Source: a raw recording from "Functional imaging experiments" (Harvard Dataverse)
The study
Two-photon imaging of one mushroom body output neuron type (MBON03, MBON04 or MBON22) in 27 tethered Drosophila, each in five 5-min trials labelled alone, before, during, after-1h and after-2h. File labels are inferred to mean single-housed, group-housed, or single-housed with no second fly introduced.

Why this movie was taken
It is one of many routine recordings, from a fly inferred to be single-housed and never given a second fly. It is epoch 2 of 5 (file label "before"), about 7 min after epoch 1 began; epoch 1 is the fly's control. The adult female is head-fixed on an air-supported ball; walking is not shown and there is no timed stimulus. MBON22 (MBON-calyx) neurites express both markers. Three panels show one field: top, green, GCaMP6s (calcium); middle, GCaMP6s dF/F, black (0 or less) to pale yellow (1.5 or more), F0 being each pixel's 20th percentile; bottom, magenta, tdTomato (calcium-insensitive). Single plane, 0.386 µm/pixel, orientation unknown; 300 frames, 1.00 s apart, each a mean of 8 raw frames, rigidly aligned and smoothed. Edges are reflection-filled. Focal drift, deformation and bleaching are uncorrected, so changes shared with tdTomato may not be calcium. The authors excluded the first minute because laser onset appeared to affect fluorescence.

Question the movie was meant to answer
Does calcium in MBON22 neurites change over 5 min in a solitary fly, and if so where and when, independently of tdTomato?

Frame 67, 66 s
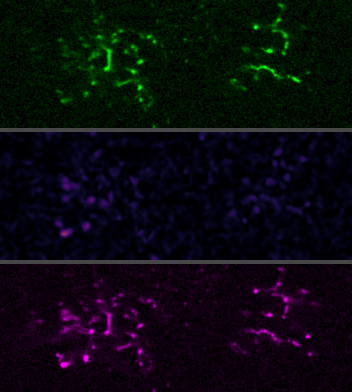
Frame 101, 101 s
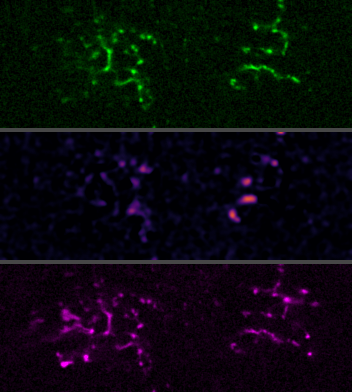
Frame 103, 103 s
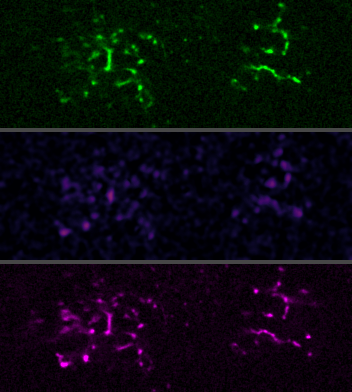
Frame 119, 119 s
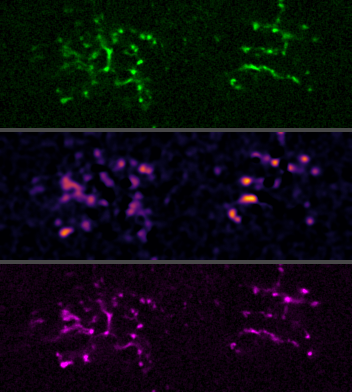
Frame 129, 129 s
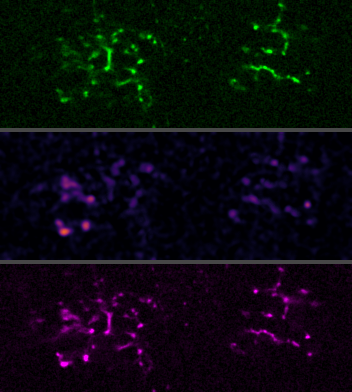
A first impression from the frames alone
Recurring calcium bouts shared by the outer sites of two separate neurite groups, with no timed stimulus. Seen in frames and measured in the notes: GCaMP6s relative to tdTomato changes about fourfold in repeated bouts (about 49-69, 102-139, 166-174, 221-235, 240-269 and 283-297 s, plus a less secure one at 3-33 s). tdTomato in the outer lower varicosities stays nearly steady. The two groups' ratios correlate at 0.97 with no lag at 1 s. The best focus control is 171 versus 179 s, when the inner tdTomato pattern is almost the same but the outer ratio differs about 2.5-fold. Inference: common synaptic drive, or one neuron reaching both groups, produces state-like activity in a solitary fly. The background does not predict such bouts.

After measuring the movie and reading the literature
Slow calcium bouts confined to outer neurites
In one lone, unstimulated fruit fly, 12 of 15 outer neurite sites on the two sides of the imaged field brightened and dimmed together with calcium over seconds to tens of seconds, while none of 33 inner sites did.

Some tests the claim needs cannot be run here: a calcium-insensitive GFP control, other MBON22 flies, walking traces and driver anatomy. What follows is one fly.

In the main movie, 12 of 15 outer neurite sites, 8 of 11 left and 4 of 4 right, brighten and dim together in GCaMP relative to tdTomato; 0 of 33 inner sites do. All 7 bouts occur on both sides. Pooled outer ratios change 3.8- and 5.5-fold, inner ones 1.2- to 1.3-fold. Left-right correlation is 0.95, against 0.44 for shifted traces. The three outer sites that fail have the green/red level of inner sites, so the classes follow labelling level as well as position; I drew the boxes after seeing the maps.

The pattern repeats in epochs 1 and 3 (13 of 17 and 14 of 17 outer sites), weakens at one hour (9 of 16) and is absent at two hours (0 of 20); no inner site follows in any epoch.

Focus does shift: right outer tdTomato changes up to 2.4-fold, and an in-sample tdTomato fit absorbs much of the left signal, though it predicts held-out frames poorly. Closely matched frames settle it: 63 and 93 differ 2.8-fold outside and 1.04-fold inside. The reader's 171 versus 179 pair is a poorer match, and the steady varicosities were partly clipped, though unclipped pixels agree. Averaging, smoothing and alignment treat both channels alike and cannot make outer-only ratio bouts (inference).

The cause is untested. One bilateral cell or common drive would both give synchrony; MBON-calyx terminals reach both crepines, but that this field shows them is inferred. Two cell types, two compartments, or left and right cells remain open.

'State-like' is only suggestive. Inner tdTomato jitter, a crude movement proxy, was lower in bouts than beside them in 3 of 3, 5 of 5 and 7 of 8 bouts in epochs 1-3, but 1 of 3 in epoch 5. With brightness control the main movie is borderline, and with tdTomato components it falls within the null range.

The nearest paper opened reports walk-linked spontaneous calcium across the fly brain, mostly increases. What is left as new is the outer-only bilateral bouts in MBON22-labelled neurites. The dataset's paper was not found. The treadmill and other-fly records in the deposit would be the decisive next test.

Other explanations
1. Focus or deformation alone. For: right outer tdTomato 2.4-fold. Against: matched pairs, 0 of 33 inner sites, epoch 5. About 0.04.
2. tdTomato clipping hides a shared change. For: clipping is real. Against: unclipped pixels 4.5-fold green, 1.3-fold red. About 0.01.
Identity of the two classes (sum to 1, all untested):
3a. Two labelled cell types. For: 4- to 5-fold green/red step, and the 3 outer exceptions carry inner-like green/red. Against: record names only MBON22. About 0.5.
3b. Compartments of one MBON22. For: label. Against: the abrupt fixed step. About 0.3.
3c. Left and right MBON22 with different levels and territories. For: bilateral terminals. Against: symmetric outer/inner layout on both sides is harder to get. About 0.2.
4. Laser onset. Against: bouts to frame 297. About 0.02; damage or decline may explain loss by 2 h (untested).
5. Jitter link is optical, not behavioural. For: weakens with tdTomato components; background-noise control is itself -0.33 in epoch 3. Against: present on inner sites alone. About 0.35.

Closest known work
Nearest: PMC10168698 (Aimon 2023; opened, passages): spontaneous walk-linked calcium across the tethered fly brain, mostly raised in walking, serotonergic neurons inhibited in some areas. Same: unstimulated, behaviour-linked activity. Differs: no MBON22 neurite result in passages read. Left as new: MBON22-labelled outer sites with bilateral bouts beside flat inner sites, in one fly.
PMC4273437 (Aso 2014; opened, passages): MBON-calyx anatomy, bilateral crepine terminals; no activity in the passages read.
PMC7909955 (opened, passages): connectome listing MBON22; no activity in the passages read.
PMC10945696 (opened): no match for MBON22 or calyx.
PMC10225628 (not opened, search abstract): larval calyx output neurons, odour intensity.

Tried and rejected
- tdTomato pattern as cause: cross-validated R2 -0.23 to 0.30; in-sample 0.67 in epoch 2, against my reading but prone to absorbing slow signals.
- Fixed rhythm: strongest periods 60, 120, 40, 120, 24 s, secondary autocorrelation 0.07-0.28; rejected.
- 171 vs 179 s as best focus control: replaced by closer pairs.
- Annulus green fold identical (1.43) in all but one epoch, 1.44 there: grey-level quantisation, not used.
- Two small right-side traces gave meaningless fold values because background-subtracted green neared zero; replaced by pooled and quartile measures.
- Between-epoch brightness not compared; display contrast is set per movie.
- Processing as the source: 8-frame averaging, smoothing and rigid alignment act alike on both channels and on inner and outer sites, so they can blur or clip but not make outer-only ratio bouts; display clipping handled; dF/F panel not used; edges excluded from sites (inference plus). Raw frames were not seen.

